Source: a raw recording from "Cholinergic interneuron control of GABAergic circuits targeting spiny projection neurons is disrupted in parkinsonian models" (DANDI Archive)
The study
The authors ask how striatal cholinergic interneurons, which release acetylcholine, influence GABAergic interneurons that regulate spiny projection neurons, and compare healthy mice with Parkinson's disease models. The imaging part records electrically evoked acetylcholine release in 280 µm sagittal brain slices.

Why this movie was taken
It is one of many repeated trials from control and model mice, not chosen for what it shows. This is a control male C57BL/6 mouse (mouse 1 of its group, slice 1, field 4, trial 3). Two-photon imaging (920 nm) of GRAB-ACh3.0, a membrane sensor that brightens when it binds extracellular acetylcholine. Left: fluorescence, fixed linear contrast. Right: dF/F against the 3 s before the pulse, from -20% (black) to +150% (white). The field is a disc 50 µm across (0.13 µm per raw pixel, enlarged 3x); black corners and central dot are unscanned. 240 frames, about 0.05 s apart, 0 to 12.28 s; one electrical pulse logged at 4.95 s from a bipolar electrode outside the field. Frames are smoothed over time (3 frames) and space, more strongly at right; fine flicker is photon noise. Motion and bleaching are uncorrected, and the last raw frames are not included. Any drug present in this trial is not stated here.

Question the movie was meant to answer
Does the sensor signal change around a single electrical pulse in control striatum, and if so when, where and for how long?

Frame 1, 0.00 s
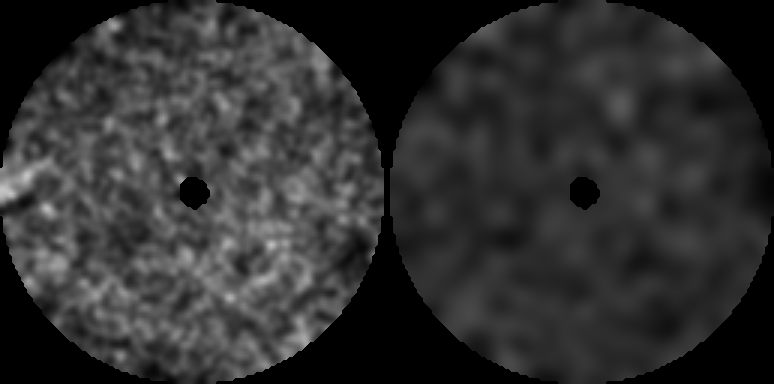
The striatal neuropil is at rest, about 5 s before the pulse. GRAB-ACh3.0 sits in the membranes of the cells expressing it, and its mottled fluorescence fills the disc as expected for tightly packed dendrites, axons and spines too fine to resolve, although much of the grain is photon noise. One brighter strip at the edge is probably a thicker or strongly expressing process, whose cell type cannot be told.

The acetylcholine comes mainly from cholinergic interneurons, a small fraction of striatal neurons whose dense axonal arbors reach nearly all of the tissue. In slices these cells often fire spontaneously. Known brakes on the signal are diffusion and acetylcholinesterase, which modelling suggests clear bulk striatal acetylcholine over hundreds of milliseconds (PMC8878708), and M2/M4 autoreceptors, which restrain further release (PMC6587740). The sensor, built on a muscarinic receptor, probably smears brief peaks.

The pulse should depolarise local axons, open their calcium channels and trigger vesicle release, so the experiment tests how much acetylcholine appears, how widely, and how long it lasts.

For now, dF/F is fairly uniform but sits about 10% above the baseline taken later, with faint patches that noise could explain. A whole-field offset this even suggests sensor that has yet to bleach, not a release event, though steady tonic acetylcholine would be hidden in the baseline itself.

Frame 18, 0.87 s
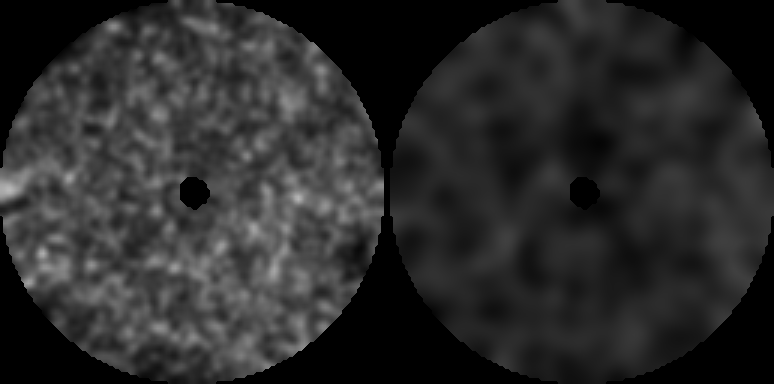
The striatal neuropil stays at rest, with no acetylcholine transient in this first second. Faint dF/F patches appear and vanish in new places between samples; the brightest of the opening ones is gone within about 0.15 s, little longer than the span of the temporal smoothing. Real local release, held by a receptor-based sensor, should linger longer, which strengthens the photon-noise reading.

Cholinergic interneurons in slices typically fire a few spikes per second, so some may well be releasing transmitter now. Unsynchronised release, diluted by diffusion and hydrolysed by acetylcholinesterase, would probably blur into a steady background that this measure cannot separate from baseline.

Overall dF/F sinks from about 10% to about 4% above the later baseline, evenly across the field. Early bleaching is the likeliest cause, though a fall in tonic acetylcholine cannot be excluded. The brighter process at the edge persists, with only small fluctuations in its outline.

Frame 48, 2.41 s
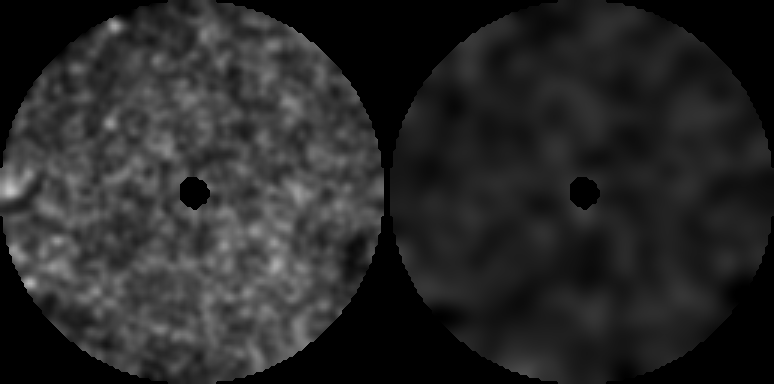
The striatal neuropil remains at rest, about 2.5 s before the pulse, and shows no spontaneous acetylcholine transient. Faint dF/F patches still change place from sample to sample, without growing, spreading or lingering as a sensor-reported release event should. If nearby cholinergic interneurons are firing, they are not producing a synchronised surge large enough to rise above the noise here.

What does persist is anatomy: the bright process at the edge, a small bright spot among the neurites, and a dark gap a few micrometres wide near the opposite edge. None has a matching, lasting dF/F change, so they probably reflect uneven sensor expression, with the gap perhaps an unlabelled cell, axon bundle or capillary.

The slight early sinking has levelled off near zero. The latest samples fall inside the baseline window, so that level is partly built in and says nothing about how much tonic acetylcholine is present.

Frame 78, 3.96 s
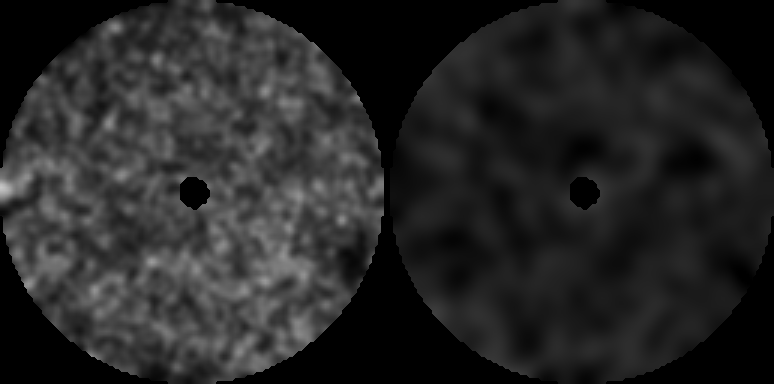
The striatal neuropil stays at rest with the pulse still about 1 s away, and no acetylcholine transient appears. Bright and dark dF/F patches keep changing place between samples, and none lasts or spreads. This whole stretch lies inside the baseline window, so its average near zero is built in, but a brief surge would still stand out, and none does. Tonic release from spontaneously firing interneurons could continue unseen.

One new piece of anatomy emerges: a thin, straight process, roughly 10-15 µm long, passes beside the disc's centre from about 2.7 to 3.4 s, then becomes hard to follow. It is probably a fine dendrite or axon carrying sensor in its membrane. Its fading more likely reflects noise or a slight focus shift than transmitter, since dF/F shows no matching line, although the heavier smoothing there could hide one. The bright edge process and the dark gap persist.

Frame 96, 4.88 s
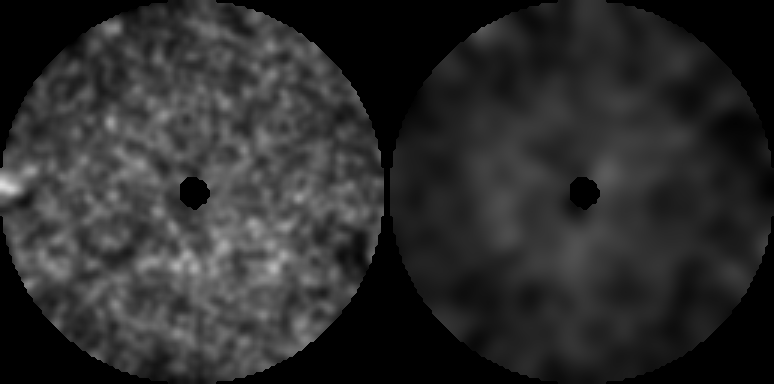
The striatal neuropil stays at rest through 4.83 s, then GRAB-ACh3.0 begins to brighten, probably the first sign of acetylcholine released by the pulse. Up to 4.83 s the field average stays at or just below zero while the dF/F patches shift as before. At 4.88 s a broad central zone, tens of micrometres across, rises together by very roughly 10-25%, larger and more coherent than the earlier flicker.

The apparent lead over the logged pulse (4.95 s) is probably not biological, because three-frame smoothing mixes in the next scan, which would span the pulse. Spontaneous synchronous release is possible but less likely.

The rim has not changed. That need not mean release begins centrally: the disc with an unscanned centre suggests a spiral scan, so the centre may simply have been sampled later, after the pulse, and the same centre-first order appears in other control fields. The breadth of the rise fits many cholinergic axon sites releasing together, but persistence in the next frames is needed to confirm it. The bright edge process and the dark gap are unchanged.

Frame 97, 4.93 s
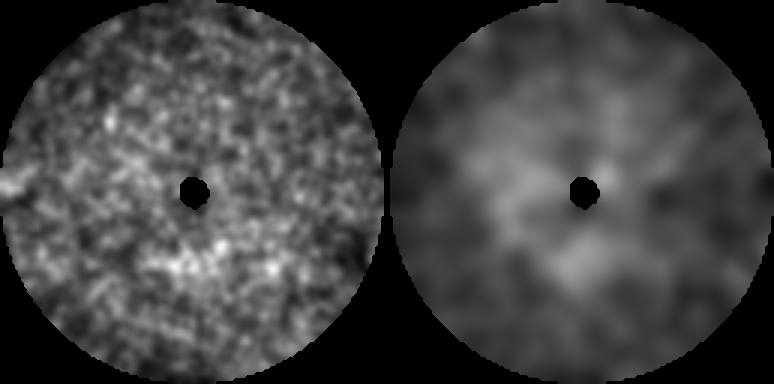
The striatal neuropil now responds clearly: extracellular acetylcholine is rising, as GRAB-ACh3.0 climbs within one frame from roughly 10-25% to about 40-80% dF/F across the central zone. The patches below, beside and just above the disc's centre that led at 4.88 s are the ones that strengthen, and a cluster of neurites below centre brightens in raw fluorescence too. This persistence makes noise an unlikely explanation and fits a synchronous volley of release from many cholinergic axon sites.

The rim now rises as well, to very roughly 15-30%, which supports the scan-timing explanation for its delay, although weaker release there is not excluded. Temporal smoothing still mixes scans from before and after the pulse, so the true onset is probably steeper than it looks.

The uneven pattern may reflect varicosity density, sensor-bearing membrane or residual noise. The bright edge process shows little dF/F gain; it may respond weakly, or simply have been sampled early.

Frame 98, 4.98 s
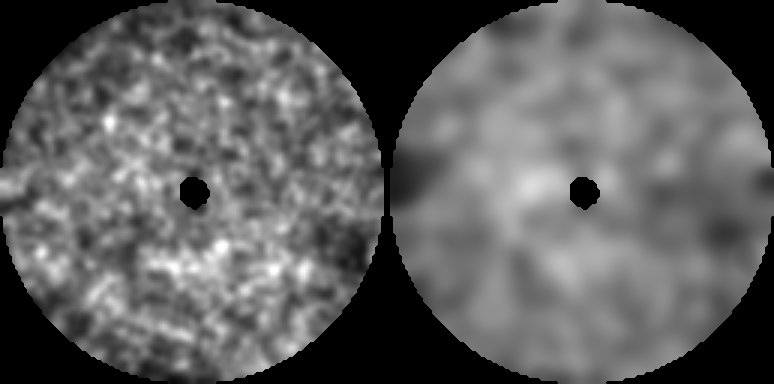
Acetylcholine now appears to be elevated across almost the whole field. GRAB-ACh3.0 at the rim jumps within one frame from about 15-30% to roughly 50-75% dF/F, while much of the centre reaches about 70-90%, with a peak near 120% just beside the centre. The rim's rapid catch-up further favours scan timing over an outward-spreading wave. Release from many axon sites at once, with diffusion bridging the short gaps between them, would fill the neuropil this way.

Two places lag. The bright edge process stays near 0% while its neighbours rise, which weakens the early-sampling explanation. Its fluorescence may come largely from intracellular or unresponsive sensor, or from autofluorescence; a small tissue shift could also mask a gain. The dark gap rises only to about 20-30%, consistent with little sensor membrane there, so neither spot shows that acetylcholine is absent.

The signal is still climbing, so clearance cannot yet be judged.

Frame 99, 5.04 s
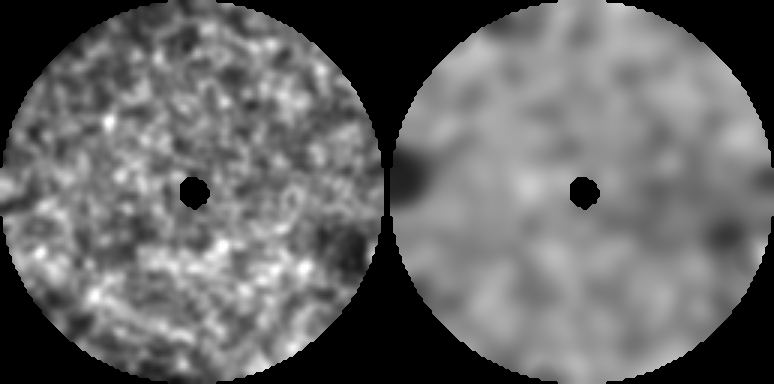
Acetylcholine binding to GRAB-ACh3.0 reaches its highest field average here, about 75% dF/F, with most of the neuropil between about 65 and 85%. The centre has already levelled off near 77-79%, and the rim catches up to about 73%, with parts of it at 90-100%. The brightest patch beside the centre eases slightly, a change within the noise. The field has evened out, so much of the earlier centre-to-rim difference was probably timing, not weaker release.

This average should now contain only scans from after the pulse. The previous one still included a scan in which the rim was probably read before the pulse, so the rim's last step up is mostly explained by smoothing. It need not mean continued release or slow mixing of transmitter between sites. The underlying rise was probably almost complete within about one scan, as a single release volley lasting milliseconds would produce.

The bright edge process stays near baseline as its surroundings fill in, sharpening its border, and the dark gap remains near 20-25%. Both gaps therefore look structural. Clearance is not yet visible in the average.

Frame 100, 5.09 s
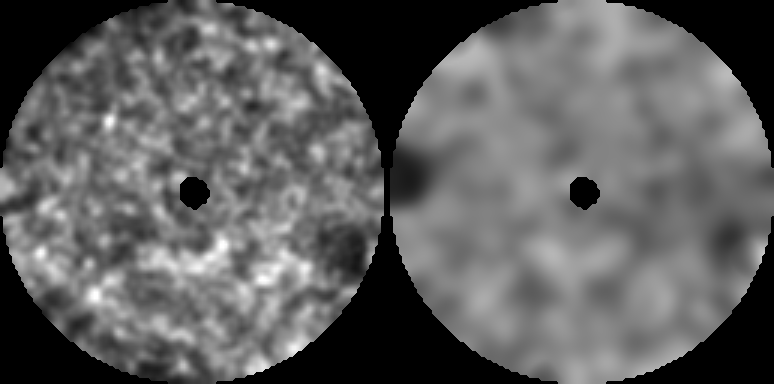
Acetylcholine binding to GRAB-ACh3.0 has peaked, and the first decline is now visible. The field average slips from about 75% to 65% dF/F, with centre and rim losing a similar amount, and the patch beside the centre falls further, from about 115% to 85%, so its earlier easing may have been real, or a noisy peak averaging out. So many places dimming together is hard to attribute to photon noise, and bleaching would not start so abruptly.

The likeliest cause is that diffusion and acetylcholinesterase remove transmitter faster than any remaining release replaces it. Sensor unbinding lags behind, so free acetylcholine has probably fallen further than the signal shows. Autoreceptors may limit renewed release, but this frame cannot test that.

Small parts of the rim remain near 85-100%, but most of it is already falling with the centre, so there is no outward-moving front. The edge process and dark gap still respond little.

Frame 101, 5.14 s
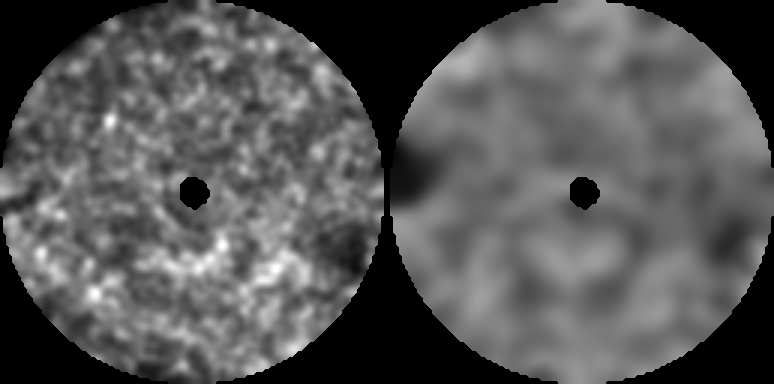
Extracellular acetylcholine is probably being cleared, because GRAB-ACh3.0 dims for a second frame running. Centre and rim fall together, from about 65% to 55% dF/F, with only a patch or two at the edge near 90-100%. A repeated fall over so much tissue makes a noisy peak unlikely and supports the turnover reported at 5.09 s.

The matching fall in centre and rim suggests that acetylcholine is lost at a similar rate throughout, without lasting longer at the rim.

The slope probably combines loss of free transmitter with its slower departure from the sensor, perhaps with some residual release. In other striatal slices, a drug that inhibits acetylcholinesterase lengthens the GRAB-ACh3.0 decay without raising the single-pulse peak (PMC13449880), so hydrolysis probably helps set this fall. A curved patch below the centre stays brighter, near 75%, where the response began early; it may mark denser release sites, or noise. The edge process and dark gap still show little gain.

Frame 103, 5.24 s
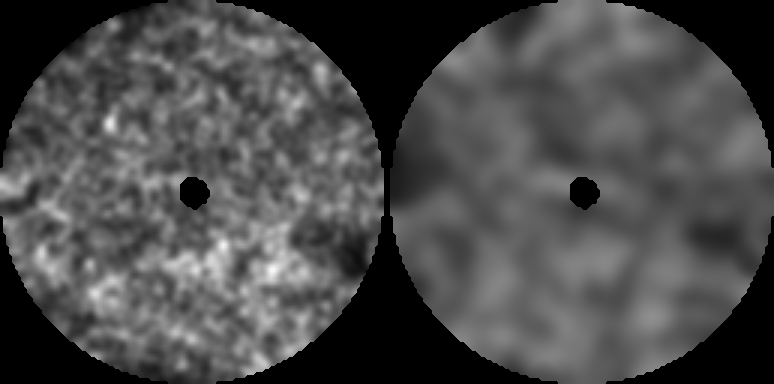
The acetylcholine signal keeps collapsing: GRAB-ACh3.0 dims at each step, and much of the neuropil now sits near 35-50% dF/F, with rim and lower patches near 50-65%. The field average, about 42%, is a little over half its peak of about 75%, 0.2 s later. A fall this fast leaves little room for substantial prolonged release. Diffusion and acetylcholinesterase have probably removed much of the free transmitter already, leaving a growing share of the signal to sensors that have yet to unbind.

The curved patch below the centre falls with its neighbours to about 50%, which weakens the idea of strong sustained local release there. The dark gap sinks too, to about 5-10%, so it probably includes a little responsive membrane or blurred signal from its surroundings.

The edge process does the opposite, rising from slightly below 0% to just above it. Lost acetylcholine binding is unlikely to explain this, and the change is within the scatter it showed before the pulse, so noise fits best.

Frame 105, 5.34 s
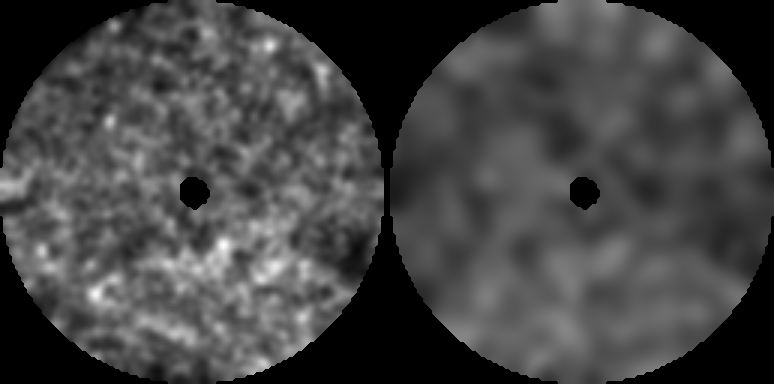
The striatal neuropil is still shedding acetylcholine, but more slowly. GRAB-ACh3.0 falls from about 35-50% to roughly 20-40% dF/F across much of the field in 0.1 s, a gentler slope than just after the peak. Slowing is expected when fewer sensors remain occupied, so no second source of transmitter is needed, although weak residual release could contribute.

The decline is becoming uneven: neuropil above and beside the centre dims most, with patches near 5-15%, while a broad zone below it holds near 40-50%. Scan timing separates rim from centre and would not readily explain this difference. The zone is also brighter in raw fluorescence, so denser sensor membrane may give a steadier reading there; slower clearance, local release, a slight focus shift or noise remain possible.

The edge process and dark gap stay near 0-10%, standing out less as their surroundings fall toward them. Baseline has not yet been regained overall.

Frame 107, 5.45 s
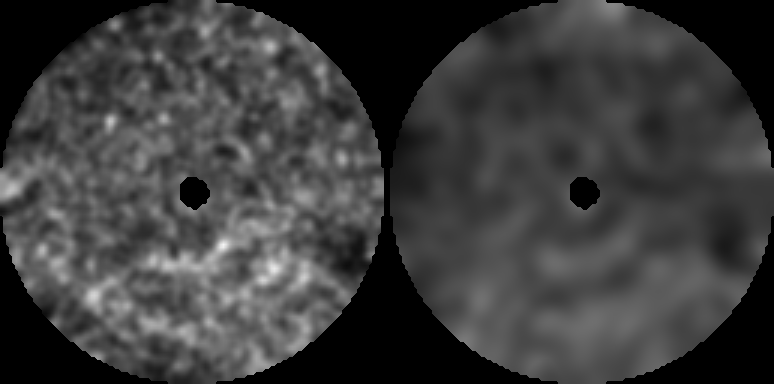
Acetylcholine continues to leave the sensor, about 0.5 s after the pulse, but clearance now looks uneven across the neuropil. Above and beside the disc's centre, GRAB-ACh3.0 slips over two frames from about 20-40% to roughly 10-25% dF/F, while the broad zone below falls only slightly, to about 30-45%.

The lower zone has now stayed high for several frames, which weakens noise as its explanation. Brighter baseline expression alone should not raise dF/F, since that is a ratio; it would mainly make the reading steadier. Slower hydrolysis, weak residual release or a slight tissue or focus shift bringing more labelled membrane into view remain possible. A shift should outlast the transmitter, so later frames may help separate these.

The dark gap is back near 0% and the edge process stays low. Elsewhere the tail probably reflects mostly sensor unbinding, with no sign of a second release.

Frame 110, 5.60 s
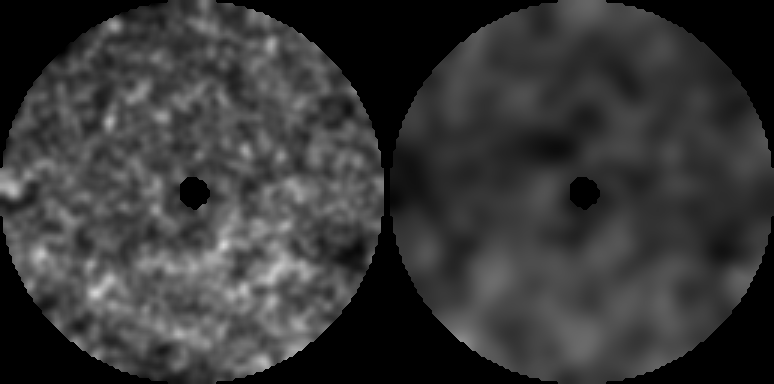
The striatal neuropil is in the slow tail of the acetylcholine response, about 0.65 s after the pulse. GRAB-ACh3.0 averages about 18% above its pre-pulse level, down from about 25% over these 0.15 s, with roughly 10-20% dF/F over much of the upper and central field. Free transmitter has probably been mostly removed, leaving sensors to unbind, although weak tonic or residual release could add to the tail.

The zone below the centre remains higher, averaging about 25% with patches to 40-45%, and brighter in raw fluorescence. Its curved band is less distinct, but the brighter and dimmer places within the zone keep largely the same arrangement as in the preceding frames, so photon noise alone does not explain them. Slower clearance, residual release or a small tissue shift all remain possible.

The bright edge process now reads about 5-10% below baseline. It hardly sensed the pulse, so a slight tissue or focus shift or noise explains this better than lost acetylcholine. A patch near the centre dips to about -10%, but it is small and new, so noise is likelier than acetylcholine falling below tonic level. The dark gap is near baseline, and no second release appears.

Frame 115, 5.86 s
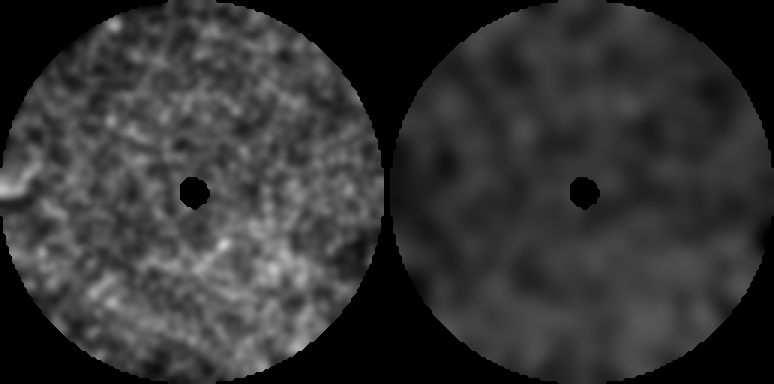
The striatal neuropil is close to its pre-pulse state, about 0.9 s after the pulse, as acetylcholine continues to leave GRAB-ACh3.0. Over these 0.26 s the upper and central field settles to roughly 5-20% dF/F, while the zone below the centre falls from an average near 25% to about 19%, narrowing the difference between them.

That delayed fall argues against a fixed tissue or focus shift as the whole explanation for the lower zone, since a lasting shift should not fade with the transmitter. Slower local clearance or weak residual release fits better. However, the bright edge process, which barely sensed the pulse, averages about 8% below its pre-pulse level from about 5.55 s onward. A small, temporary shift may therefore be under way and could add to the lower zone's excess.

The dip near the centre is gone by the next frame, confirming it as noise rather than acetylcholine below tonic level. No second release appears.

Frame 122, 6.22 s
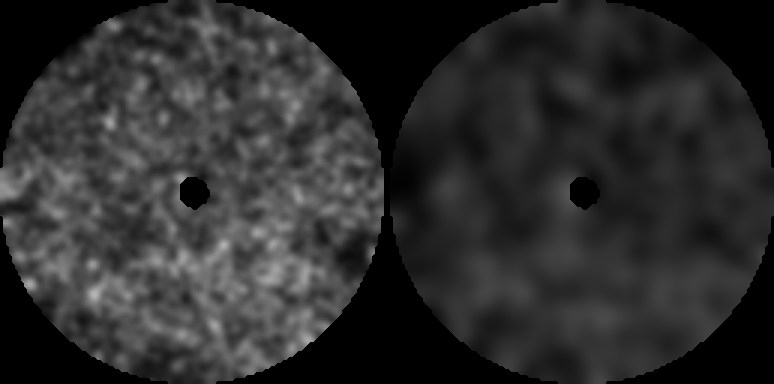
The striatal neuropil has nearly returned to its pre-pulse state about 1.3 s after stimulation, with only a faint acetylcholine tail left. Over these 0.36 s, GRAB-ACh3.0 settles from roughly 10-15% to about 5% dF/F across the upper and central field, and from about 19% to 12% in the zone below the centre. This shared, slow decline fits the last of the evoked acetylcholine leaving the sensor, with tonic release now probably supporting a level close to the original.

The lower zone's continued fall favours a fading transmitter tail, but its remaining brightness could still include a small focus shift. The bright edge process dims further in raw fluorescence, to roughly -10 to -15% dF/F. It gained almost nothing from the pulse, so a slight shift explains this better than acetylcholine dropping below tonic level.

A patch above the centre, already somewhat brighter than its surroundings, reaches about 35% near 6.06 s but is back near 10% by 6.17 s without spreading; it is probably noise, not a second release.

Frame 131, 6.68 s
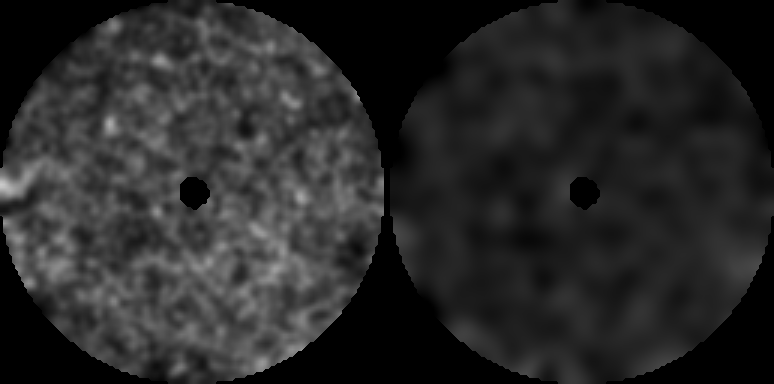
The striatal neuropil is back near its pre-pulse acetylcholine level about 1.7 s after stimulation. GRAB-ACh3.0 averages about 1% dF/F, with most of the field between about -10 and +10%, and the zone below the centre, last to recover, has dropped from about 12% to 2-5%, a small trace above the rest. Slower local clearance or weak residual release there fits this gradual fade. A temporary tissue shift remains a real alternative, because the bright edge process stayed dim through the same tail and recovers only now.

In other slice work, cholinergic interneurons can pause after a synchronous volley. No broad, lasting undershoot appears here, but a small fall in tonic acetylcholine could hide in the noise or beneath leftover sensor signal.

The bright edge process regains most of its raw fluorescence and its sharp dark border, while narrow patches beside it stay near -15 to -20%. This supports a slight movement behind its earlier dimming. Other patches come and go without spreading, so no second release is evident.

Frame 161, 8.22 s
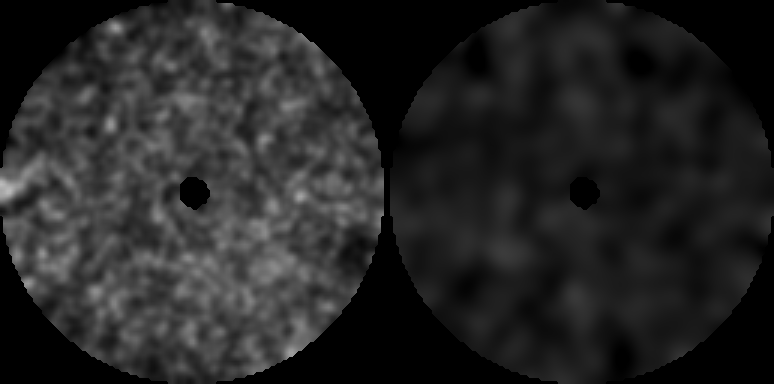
The striatal neuropil stays at rest from about 1.7 to 3.3 s after the pulse, with acetylcholine binding to GRAB-ACh3.0 back around its pre-pulse level. dF/F averages near zero, slipping to about -2% at the end, and patches from about -20% to +15% change place between samples without growing or spreading, as they did before stimulation. The single pulse therefore produced one transient, with no visible second release or rebound from cholinergic interneurons.

No sustained, field-wide undershoot appears either. A firing pause could still be missed if it was brief or if tonic acetylcholine contributes little to the baseline fluorescence; slight bleaching could also offset or mimic small changes.

The zone below the centre still averages about 2-3% above the rest until roughly 8 s, then matches it. This may be a last trace of its slow tail or tissue settling back. It remains somewhat brighter in raw fluorescence, as it was before the pulse, so that standing brightness is probably sensor density. The bright edge process and dark gap persist, so the tissue has not moved far.

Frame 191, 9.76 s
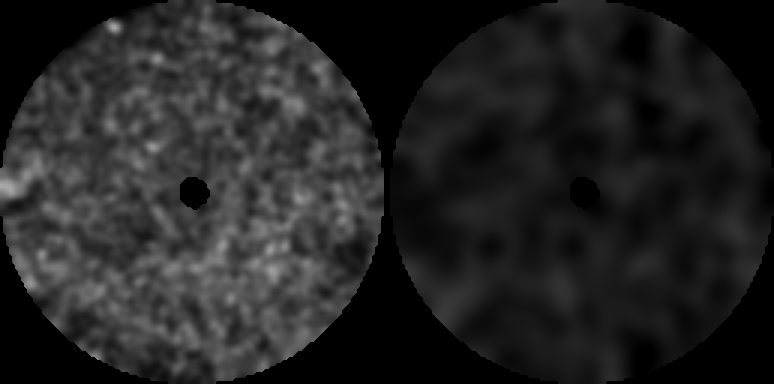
The striatal neuropil remains at rest about 3.3 to 4.8 s after the pulse, with no second acetylcholine release. GRAB-ACh3.0 flickers as it did before stimulation. The strongest patch, near the lower edge at 9.51 s, reaches only about 20-25% dF/F and has lost its compact shape 0.25 s later without spreading, so photon noise explains it better than local release.

Overall dF/F may sit slightly below zero, by perhaps 5%, in the later samples. Bleaching is the likeliest cause of so small and slow a sag; a cholinergic interneuron pause would be expected sooner after the volley, though slightly lower tonic acetylcholine cannot be excluded.

The bright edge process softens at 9.76 s but stays in place, as does the dark gap, so the tissue has not moved far. A short, thin streak beside the centre may be part of the fine process seen near 3 s, but it is too faint to be sure.

